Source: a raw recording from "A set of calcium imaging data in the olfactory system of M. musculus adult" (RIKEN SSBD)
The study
In vivo two-photon GCaMP imaging at several levels of the adult mouse olfactory system (sensory neurons, their axon terminals in glomeruli, mitral/tufted cells), comparing activity during nasal airflow and during odors at several dilutions.

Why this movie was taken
It is one of many recordings, not chosen for what it shows, and may be uneventful. A tracheotomized mouse gets artificial sniffing (one cycle per 0.6 s, inferred) and valeraldehyde 1:100 (inferred from the file label) for 12 s. Onset near 55 s is inferred from other sampled trials; no stimulus or breathing trace exists. GCaMP3 reports calcium in mitral/tufted cells, probably dendrites in glomeruli (inferred). Both panels show the same 342 x 24 µm strip. Top: gray fluorescence, lightly smoothed. Bottom: dF/F against the mean of 48-53 s, the first 5 s of the movie: black no change, red +30%, yellow +80%, white +150% or more, blue -25%, cyan -50%. The map is blurred (4 µm) and detector offset is not subtracted. Frames are 0.100 s apart, each the mean of 3 scans, about 6 per sniff cycle, covering 48.0-75.9 s of an 81 s recording. Motion and bleaching are uncorrected; no boundaries are labelled.

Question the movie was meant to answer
Does mitral/tufted calcium signal change during sniffing and odor exposure, and if so where, when and in which direction?

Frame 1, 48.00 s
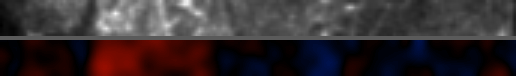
Mitral and tufted cells are the olfactory bulb's output neurons. In the usual arrangement, each sends one apical dendrite into a single glomerulus, where its tuft receives glutamate from sensory axons that share one odorant receptor, while periglomerular and short-axon cells adjust or suppress that input. Sister cells share a glomerulus, so their calcium tends to rise together across a patch tens of micrometres wide. Airflow alone can drive this circuit, probably because sensory neurons respond to mechanical as well as chemical stimuli; output neurons lock to the sniff even without odor (PMC7378796). The experiment asks what artificial sniffing does by itself and what valeraldehyde, expected near 55 s, then adds or suppresses.

Before odor, the dendrites are not equally active. One compartment about 80 µm across, the size of a glomerulus and filled with bright, branching processes that are probably tufts, has GCaMP3 signal about 10% above its own 48-53 s mean, and about 15% in the part nearest a dark gap. Its edges are sharp, and neighbouring neuropil lies near its mean or slightly below, which argues against a field-wide brightness change. The tufts there may be at the calcium peak of a sniff cycle, or in a slower spontaneous event; a single frame cannot separate these. The dips of a few percent elsewhere are within what noise could produce, so I would not call them inhibition.

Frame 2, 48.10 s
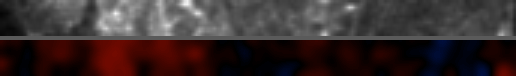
The tufts in the active compartment still hold raised calcium, about 14% above their mean in the part nearest the dark gap and somewhat patchier, 7-10%, across the rest. Because the same region, with much the same borders, is elevated in two separate frames, this is unlikely to be detector noise and fits shared input to sister dendrites of one glomerulus. Persistence for 0.1 s does not tell us whether the cells are still firing: in other cells GCaMP3 decays over about 0.2 s or more (222-245 ms in cardiac myocytes, PMC4630588), so the signal could outlast a burst driven by the last airflow pulse.

Across the gap, the neighbouring neuropil, possibly a second glomerulus, stands only about 4% above its mean. It could be in the same sniff cycle, but a change this small is within frame-to-frame flicker. The weak dip farther along the strip has already vanished while others have appeared elsewhere, which supports reading these dips as noise, not inhibition.

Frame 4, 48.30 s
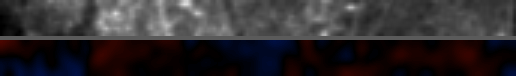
The tufts in the active compartment are losing calcium. Their GCaMP3 signal falls in two successive steps, from about 9% above the mean to 7% and then 2%, with the last excess, about 5%, on the side nearest the dark gap. A steady fall across the whole compartment suggests that glutamate drive from the sensory axons has weakened or stopped, letting pumps and exchangers clear dendritic calcium faster than it enters. Losing most of the excess in 0.2 s is quick for GCaMP3, so firing had probably subsided by about 48.1 s. The bright branches stay in place, which makes tissue movement a weaker explanation.

This favours a brief event over a slow spontaneous one. If sniffing drives it, calcium should rise again near 48.6-48.7 s. The neuropil across the gap crested at about 5% at 48.2 s and slips to about 2% below its mean, so it falls together with the first compartment. That fits a shared cycle, but one small swing cannot prove it, and the dip is too small to call inhibition.

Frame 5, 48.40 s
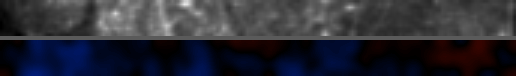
The tufts in the active compartment have finished their event: the last few percent of extra calcium is gone, and GCaMP3 signal there now sits about 3% below its mean. Drive from the sensory axons has probably stayed low long enough for the dendrites to clear what they took in. Because the 48-53 s reference averages peaks and troughs together, a resting dendrite should read a little below zero, so this undershoot need not involve inhibition.

The neuropil across the dark gap dips further, to about 7% below its mean over most of its width. Both regions being low together fits the trough of a shared sniff rhythm, though periglomerular suppression or a small focus shift could also lower the signal. Near the strip's opposite end, a faint patch stays about 3-4% up, well within the flicker.

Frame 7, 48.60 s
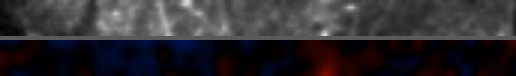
The mitral/tufted dendrites pass through a calcium trough and begin to rise again, on time for a 0.6 s sniff. The first compartment sinks to about 5% below its mean at 48.5 s and turns up slightly to 3% below at 48.6 s. The neuropil across the dark gap turns up more clearly, from 6-7% below at 48.4-48.5 s to about 1% below. A rebound expected near 48.6-48.7 s has therefore started, although it is weak in the first compartment; so brief a dip needs no active inhibition.

Farther along the strip, a third group of dendrites joins in. Around a small dark profile with a bright point beside it, GCaMP3 signal goes from about 4% below the mean at 48.4 s to 5% above it, up to about 15% at the brightest spot. This happens while the other two regions also turn upward, so a common airflow pulse is likelier than an isolated dendritic event. Within this region the rise is strongest over only about 10 µm, so it may begin in one or a few dendrites, though a small focus shift at such a bright structure could mimic it. The faint patch near the far end has largely faded, so it was probably flicker.

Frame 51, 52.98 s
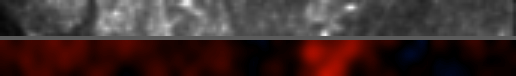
Before the expected odor time, the mitral/tufted dendrites follow the sniff rhythm. Across the dark gap, GCaMP3 crests every 0.6 s from 48.2 s onward, usually swinging about 5-10% either side of its mean, and the first compartment beats with it, often in step. In the latest beat the first compartment goes from 6% above its mean at 52.38 s to 6% below at 52.68 s and back to 5% above. The early event was therefore one beat of airflow-driven input, probably through mechanosensitive sensory neurons or residual odor. Beats vary: the first compartment misses most of one near 48.7 s, then reaches 11% at 49.4 and 51.2 s. Sideways tissue movement at the sniff rate is negligible, so it does not explain the rhythm; axial movement is not excluded.

The dendrites around the small dark profiles beat more weakly on a slower drift, low near 50.7 s and rising after 52 s. In the last beat they turn upward in the same frame as the first compartment and reach about 17%, staying about 5% up at the low. The active region spans tens of micrometres, making part of a glomerulus likelier than a single dendrite; slow input or incomplete calcium clearance between sniffs could hold it up. The neuropil farther along pulses by barely 1%, so the drive is local.

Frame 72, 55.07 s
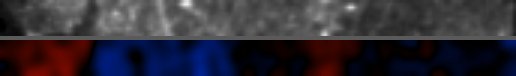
The mitral/tufted dendrites across the dark gap have probably just received new input. Their GCaMP3 signal goes from about 6% below its mean at 54.98 s to about 10% above it at 55.07 s, far more than the faint crest of 3% near 54.78 s. One 0.6 s sniff cycle earlier they were 7% low, so airflow rhythm alone predicts a trough here. The timing fits valeraldehyde reaching receptors that feed this glomerulus, though a single frame cannot exclude a spontaneous event. The dendrites around the small dark profiles, which stayed about 3% below their mean through the preceding cycle after their slow rise had subsided, go up to about 6% at the same moment.

The first compartment is at its ordinary sniff trough, about 8% low: it was equally low near 54.48-54.58 s and crested weakly, near 2% below its mean, at 54.78 s. Its pre-odor troughs were usually 5-10% low, so no suppression is needed. What is new is that the neighbouring dendrites leave this shared trough early. The divergence is sharp at the gap, arguing against a shared focus shift and for odor input reaching one glomerulus first.

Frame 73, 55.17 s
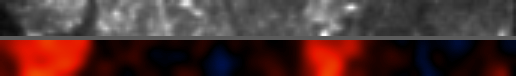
The mitral/tufted dendrites across the dark gap are taking up more calcium, so last frame's rise was the start of a real response. GCaMP3 climbs from about 10% to 31% above its mean across the whole patch and stops at the gap, as expected if sister tufts share one glomerulus's input. It now far exceeds the largest sniff crest seen there before odor, about 12%. Valeraldehyde is therefore the likelier drive, although onset is inferred.

The dendrites around the small dark profiles jump from about 6% to 27%. They had reached only about 17% at the top of their slow pre-odor rise, so most of this step is probably odor as well.

The first compartment recovers from 8% low to about 2% above its mean. Its preceding crest was at 54.78 s, so a rise now toward a crest near 55.4 s is its ordinary rhythm, and any odor share cannot yet be told. The neuropil farther along barely changes, arguing against a field-wide brightness artefact.

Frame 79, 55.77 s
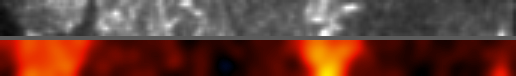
The mitral/tufted dendrites now show a sniff rhythm riding on sustained excitation, consistent with valeraldehyde arriving in pulses. Across the dark gap, GCaMP3 peaks about 43% above its mean at 55.27-55.37 s, falls to 23% at 55.57 s, then climbs again to about 40%. The dendrites around the small dark profiles respond more strongly, reaching 54% on average and more in their brightest part, dipping to 37% and returning to 53%. Both now bottom out well above their pre-odor lows. Each new pulse of input probably arrives before calcium has cleared and GCaMP3 has decayed, though continuous odor drive could also hold the signal up.

The first compartment joins in more modestly. It crests at about 22% at 55.37 s, roughly double its largest pre-odor beats of about 11%, and bottoms out about 4% above its mean at 55.67 s, when before odor its lows lay below it. Airflow alone therefore does not explain it well: valeraldehyde probably adds weak input to these tufts, or light from more active tissue outside the focal plane adds to their signal. The neuropil beyond it gains about 5-10% as well, much less than the responsive glomeruli.

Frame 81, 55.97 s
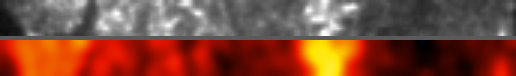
The mitral/tufted dendrites are reaching the crest of another sniff beat, and the odor-responsive regions build on the last one. Around the small dark profiles, GCaMP3 climbs to about 73% above its mean, and to 85-95% in the brightest part, from an earlier peak of 54%; across the dark gap it peaks at about 50% at 55.87 s, from 43%, and has begun to ease. Both gain mostly in the first 0.1 s. Incomplete calcium clearance, slow GCaMP3 decay or growing valeraldehyde drive could each produce this stacking.

The first compartment rises from about 10% to 23%, the same height it reached at 55.37 s, one 0.6 s cycle earlier. It also gains most in the first 0.1 s but is still rising when the dendrites across the gap turn down. Before odor these two crested nearly together; odor has therefore brought the glomerulus across the gap forward within the sniff cycle, probably because stronger receptor drive reaches firing threshold sooner. The neuropil between the first compartment and the dark profiles also gains, to about 15%, well above its pre-odor flicker, through weak input or out-of-focus light. Neuropil beyond the profiles rises only to about 7%, while a small bright structure at the far end holds about 25-30%.

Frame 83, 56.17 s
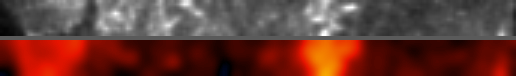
The mitral/tufted dendrites are emptying between sniff beats, but the odor-responsive regions stay loaded. Around the small dark profiles, GCaMP3 falls steadily from about 73% to 47% above its mean; across the dark gap it falls from about 45% to 27%. Both remain at or above their low one 0.6 s cycle earlier, 37% and 23%, so sniff-paced input is still riding on sustained excitation, with at most a slight build-up of the floor.

The first compartment drops over the same 0.2 s from about 23% to 10%, losing more than half its excess, while the other two keep about two-thirds of theirs. If slow clearance alone held calcium up, all three should lose similar fractions, so continuing glutamate drive, probably from valeraldehyde lingering at the receptors, likely contributes; slower indicator decay at high calcium could also do this. The small far-end structure fades only a little, from about 25% to 20%.

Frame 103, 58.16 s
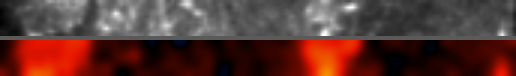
The mitral/tufted dendrites have settled into a sustained response that still pulses with each sniff, and it has stopped building and begun to sink. About 3 s into the inferred valeraldehyde exposure, successive crests around the small dark profiles fall from about 73% at 55.97 s to 68, 64 and 58%, with lows now near 32-36%. Across the dark gap, crests ease from 50% to about 43%, with lows near 21%. Receptor adaptation, presynaptic inhibition of sensory terminals or bleaching could each cause this, so the stacking was only an early phase.

The first compartment's crests fall too, from 23% to 13-15%, and it empties to about its mean. Since its first odor beats stood well above its pre-odor ones, the odor-added part of its input is probably fading through adaptation or lateral inhibition from the active glomeruli, but there is no drop clearly below baseline to show suppression.

The small far-end structure has strengthened to about 30% at its peak, over 40% at its brightest, and falls to 15-20% nearly in step with the others, so it is probably a sniff-driven dendrite, or the edge of another responsive glomerulus.

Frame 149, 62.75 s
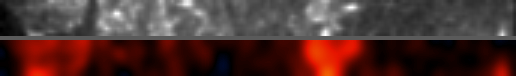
Both odor-responsive groups of mitral/tufted dendrites are adapting about 8 s into the inferred valeraldehyde exposure, somewhat faster across the dark gap. There, GCaMP3 now swings between about 10% and 31%, against 21-23% and 43-50% in the first beats: the floor and the crest have both come down while each sniff still adds about 20 points. The sustained part has shrunk more than the sniff-paced part. Around the small dark profiles the swing is about 33-51%, down from crests above 60%, so these dendrites have lost ground too. Averaged over whole beats, the glomerulus across the gap keeps about 60% of its early response and the dark-profile group about 75%. In other work, habituation of glomerular responses after prolonged odor reflected reduced input from sensory neurons (PMC4585128), which would fit, but stronger presynaptic inhibition or bleaching could contribute.

The first compartment falls to about 4% below its mean, then reaches 15% at 62.55 s, about 0.1 s after the other two. Its crests vary from beat to beat, from 25% at 58.96 s and 23% at 60.75 s to about 10% in many others, so a single weak beat does not show failing drive. Its lows match or exceed its pre-odor troughs and need no odor-evoked inhibition. The far-end structure keeps pulsing, to about 20%, down from its earlier 30%.

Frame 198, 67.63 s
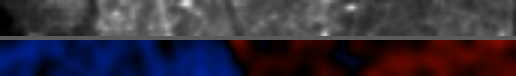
The mitral/tufted dendrites lose the odor drive at about 67 s, when a 12 s valeraldehyde exposure should end (inferred). Until then each sniff still pulses them. Around the small dark profiles, crests step down from about 51% to 38% at 63.05 s and stay near 34% until a last, larger beat of 42% at 66.73 s; GCaMP3 then drains to about 19% by 67.13 s and near zero by 67.63 s, with no clear beat on the way. That decay is compatible with pumps clearing calcium after glutamate input falls. Across the dark gap, beats between about 6% and 28% continue until 66.7 s; the dendrites then fall to 2% by 67.03 s, make a weak crest of 6% and end about 7% low. The far-end structure fades too.

The first compartment still pulses, but its crest drops from about 8-11% to 1% at 67.33 s, between lows of 7-8% below its mean. The drop coincides with the end of odor, so the higher beats during exposure probably included odor-added input, and airflow alone now remains; adaptation or lasting periglomerular inhibition could lower it further. Neuropil beyond the dark profiles has drifted up to about 8%, starting near 65.7 s, before the odor ended, which argues against uniform bleaching and suggests a slow focus change there.

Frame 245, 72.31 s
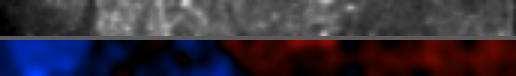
The bulb circuit has returned to airflow-driven activity, about 5 s after the inferred end of valeraldehyde, but one glomerulus is left low and pulses weakly. Across the dark gap, mitral/tufted dendrites sink to about 14% below their mean and stay there, yet every sniff still lifts them: in the latest beats GCaMP3 swings between about 18% and 7% below the mean. The pulse averages roughly 60% of its pre-odor size. Sniff drive to these tufts is therefore reduced, not silenced. Lingering receptor adaptation, periglomerular inhibition or an after-hyperpolarization could do this. Three repeat recordings of the same odor show the same 12-15% undershoot with a smaller pulse, so chance focus drift is an unlikely cause.

The first compartment swings from about 10% below its mean to 2% above it at 72.11-72.21 s, a slightly smaller beat than before odor on a baseline about 5% lower. The dendrites around the small dark profiles also pulse, from near their mean to about 11%, without the sustained odor floor. Neuropil farther along remains about 5-8% up. It stays near baseline in the repeat recordings, so slow drift is the likelier reading there.

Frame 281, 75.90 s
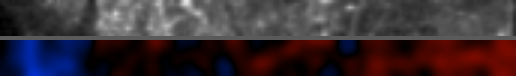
The bulb circuit is still following airflow about 9 s after the inferred end of valeraldehyde, and recovery differs between glomeruli. In the first compartment, GCaMP3 stays about 8-9% below its mean until 75.50 s, crosses it at 75.60 s, crests near 8% at 75.80 s and is almost back by 75.90 s. This last beat matches its pre-odor crests, so those tufts can still respond fully and their weaker crests were not lasting bleaching; the beats just before it reached only the mean or less, so recovery is uneven.

Mitral/tufted dendrites across the dark gap remain below their mean but keep their 0.6 s pulse and are slowly climbing, from about 14% low on average at 70-72 s to about 10% low at 74-76 s; the latest beats swing between about 16% and 6% below. A gradual return is not what continuing bleaching would produce, and fits fading adaptation or periglomerular inhibition. The dendrites around the small dark profiles pulse only from near their mean to about 6%, so their odor-evoked excitation has ended. Farther neuropil stays up, as drift would produce.

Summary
Sensory axons release glutamate onto mitral/tufted dendrites in glomeruli, where local interneurons shape the input; GCaMP3 reports the resulting calcium. Before odor, the first compartment and the neuropil across the dark gap rose and fell every 0.6 s, by about 13 points from trough to crest, with the artificial sniff; the dendrites around the small dark profiles beat more weakly. At 55.07-55.17 s, near the expected valeraldehyde onset, dendrites across the gap and around the dark profiles were strongly excited. They reached about 50% and 73% above their means by 55.9-56.0 s, pulsing each sniff on a sustained floor. The first compartment crested at 22-23%, about twice its largest pre-odor beats, so odor probably added weaker input there too.

Both strong responses declined during exposure and were roughly halved by 65-66 s, while each sniff still added about 15-20 points. The last full beat came at 66.6-66.8 s; the dark-profile dendrites then drained to near baseline by 67.6 s. Afterward all three regions kept a sniff pulse, but dendrites across the gap sat about 14% low with a pulse roughly 60% of its pre-odor size, and were slowly recovering at the end.

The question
Yes, for both parts, with limits. During sniffing alone, calcium pulses at 0.60 s in the first compartment and across the gap from the start of the movie to odor onset, and the same rhythm appears in three repeat recordings. Sideways movement at that rate is negligible; axial movement is not excluded, and no breathing trace confirms the phase.

During odor, calcium rises across the gap and around the dark profiles, less in the first compartment and at the far end, from about 55.1 to 67 s. The roughly 12 s duration and its repetition in all four recordings support valeraldehyde as the cause, although no stimulus trace or blank trial confirms it. A small rise of neuropil elsewhere could be weak input or out-of-focus light. After odor, signal falls below the mean across the gap in every recording, so it is an odor-linked change rather than chance drift; whether it is inhibition is unproven.

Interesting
First, the post-odor low across the gap: reduced baseline and smaller sniff pulses, not a lost rhythm, recovering over seconds, while the first compartment is only about 5% low. High confidence that it is real and local, low in its cause: receptor adaptation, periglomerular inhibition or after-hyperpolarization. Image sensory terminals, and block GABA receptors locally.

Second, odor shifts timing in one glomerulus. Before odor the gap region and first compartment crest almost together; during odor the gap region moves about 60 ms earlier in the sniff cycle (40-70 ms across the four recordings), while the first compartment and dark-profile dendrites barely move, and it returns most or all of the way afterward. Stronger receptor drive reaching threshold sooner could explain this. Moderate to high confidence in the shift. Compare several dilutions with a recorded airflow trace.

Third, the two strong responders adapt on slightly different courses: by about 62 s the gap region keeps 60% of its early response and the dark-profile dendrites 75%, in the same direction in the repeats, though by 65-66 s both keep about half here. Habituation elsewhere reflected reduced sensory input (PMC4585128). Low to moderate confidence, because the gap region's undershoot may contribute.

Fourth, the dark-profile dendrites drift slowly before odor: lowest near 50.7 s, highest near 53 s, slightly low again before onset. Spontaneous network activity, centrifugal input or focus movement could cause it. Record longer baselines with airflow on and off, plus motion correction.

